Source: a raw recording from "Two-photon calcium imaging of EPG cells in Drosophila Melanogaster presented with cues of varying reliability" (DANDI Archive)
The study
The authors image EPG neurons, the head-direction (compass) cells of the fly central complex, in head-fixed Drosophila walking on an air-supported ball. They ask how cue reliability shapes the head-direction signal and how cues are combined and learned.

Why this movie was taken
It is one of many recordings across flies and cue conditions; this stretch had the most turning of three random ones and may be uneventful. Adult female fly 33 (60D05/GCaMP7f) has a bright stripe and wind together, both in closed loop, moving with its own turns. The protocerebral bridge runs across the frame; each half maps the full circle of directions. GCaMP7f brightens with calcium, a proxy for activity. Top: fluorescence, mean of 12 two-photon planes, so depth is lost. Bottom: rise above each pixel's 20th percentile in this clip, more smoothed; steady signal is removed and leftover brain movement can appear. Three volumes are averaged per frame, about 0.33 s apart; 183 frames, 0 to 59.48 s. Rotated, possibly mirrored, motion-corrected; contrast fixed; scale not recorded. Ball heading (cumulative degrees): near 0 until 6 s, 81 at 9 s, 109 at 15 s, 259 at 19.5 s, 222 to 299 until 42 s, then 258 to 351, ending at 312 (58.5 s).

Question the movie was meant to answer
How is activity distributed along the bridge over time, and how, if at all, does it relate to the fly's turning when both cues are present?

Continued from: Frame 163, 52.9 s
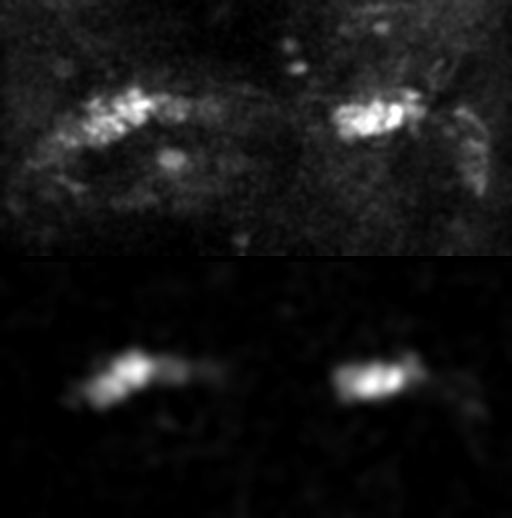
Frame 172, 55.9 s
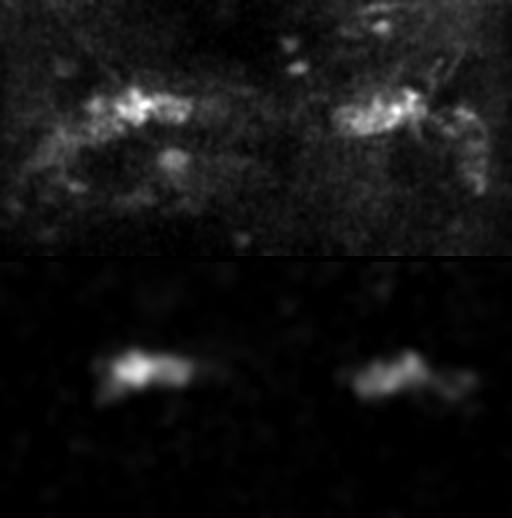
The compass tightened, then rotated backward, in the direction of its 49.3 s step. From 52.9 to 54.3 s the EPG bump sharpened and edged forward, by about 15°, as its edges fell away. One half lost its medial shoulder, and the other lost its faint lateral tail and then began to dim at its medial end. Narrowing with a strong core fits recurrent excitation balanced by inhibition.

From 54.9 s the bump shifted backward. The medial shoulder returned and strengthened by 55.2 s, staying strong through 55.9 s as that half's lateral cells faded. In the other half, the medial end kept weakening, weight moved laterally, and weak activity reached the next glomerulus toward the tip. Here some trailing cells dimmed before those ahead gained, so excitation does not always lead.

Peak GCaMP7f fell, most clearly in the laterally moving half, probably because activity was shared across a broader bump. The fly turned the same way: heading fell 30°, from 325° at 54 s to 295° at 55.5 s, while the bump moved back about 45°. A turn acting through PEN neurons, with both cues moving accordingly, is the likely cause, and the compass keeps its starting alignment to within about 25°.

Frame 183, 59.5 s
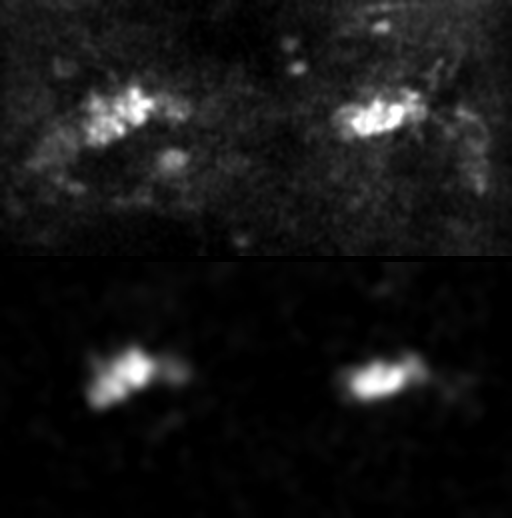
The compass rocks around one heading estimate and finishes slightly forward of where it was at 55.9 s, so the backward shift was not lasting. At 56.2 s the EPG bump was weak. From 56.5 to 57.2 s it strengthened and moved forward: one half's lateral cells recovered, and the other half's core brightened while activity toward its tip faded. Heading rose too, from 295° at 55.5 s to 309° at 57 s. By 58.2 to 58.8 s the bump had slipped backward by about 20°, with the medial shoulder and the opposite lateral activity returning. At 59.5 s it was forward again, with brighter cores and smaller backward shoulders, consistent with recurrent excitation and inhibition concentrating it. Heading barely changed from 57 to 58.5 s, so the rocking reflects either small unsampled turns acting through PEN neurons or attractor jitter.

Heading is cumulative, so 312° at 58.5 s is 48° short of a full circle from the start. The bump then lies about 55° behind its starting position, which is what the starting alignment predicts. The compass slipped by up to about 145° during the early turns but ends matched to heading again. Restoring the original alignment with both cues available suggests that stripe or wind pulled it back, though which one, if either, remains unknown.

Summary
EPG neurons hold the fly's heading as one activity bump, copied in each half of the bridge. From other work, recurrent excitation and broad inhibition shape the bump, PEN neurons rotate it, and ring-neuron cue input, including wind (PMC9477501), anchors it. GCaMP7f showed matched patches nearly fixed through about 6 s, a brief advance and withdrawal (8.5 to 12 s), then stepwise forward rotation from about 15.4 s during the large turn. Between 24 and 41 s the bump rocked around the seam where the ring wraps. After 41.5 s the main bump moved backward onto its starting cells, and two peaks coexisted from about 43.8 to 46 s before one won. From 48.4 s the single bump followed the fly back and forth to the end.

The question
Largely answered for this clip. Activity was usually one compact patch per half, shifting the same way along the bridge (0.0, 17.3 s), or straddling the seam as tip and central patches (34.3 s); at 45.1 s each half held two. Increasing heading usually went with forward movement, but the alignment was not constant. Taking each half as 360°, the bump lagged heading by about 70° after the first turn (9 to 14 s) and about 145° after the second (18 to 24 s), then by roughly 95 to 155° until 43 s. After the two-peak episode it returned to its starting alignment and stayed within about 35° of it from 48.4 to 58.5 s. Individual turns were often followed well, such as 77° of heading against about 90° of bump near 32 to 35 s. Under the same paired cues, fly 40 kept a much steadier alignment through more than a full turn, so such slipping is not universal. Heading every 1.5 s is too sparse to measure lag precisely, and this clip cannot separate stripe from wind.

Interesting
First, the EPG network briefly held two peaks about 150° apart (45.1 s), while the fly turned forward to nearly its starting heading. One peak lay where the slipped estimate would have moved with the turn, the other over the starting cells, and the latter won. Cue input may thus have restored the original alignment by competition. The two peaks are fairly certain; the cause is a guess. Shift stripe or wind suddenly and look for the same split.

Second, the bump lost about one whole revolution relative to the ball, by under-rotating in the early turns and then returning backward. Weak turning input followed by cue correction could explain this. The slip and recovery are well supported; the path through the split is less certain. Track phase in the ellipsoid body, with and without cues.

Third, EPG activity fell in both halves without moving (1 to 3 s) and stayed weak near 38 to 40.5 s, both while heading was nearly constant. Activity was strong near 5 s without turning, so turning alone does not set it; reduced locomotor drive is possible, and dim glomeruli near the seam may add to the later low. Correlate amplitude with walking speed and image PEN neurons simultaneously.

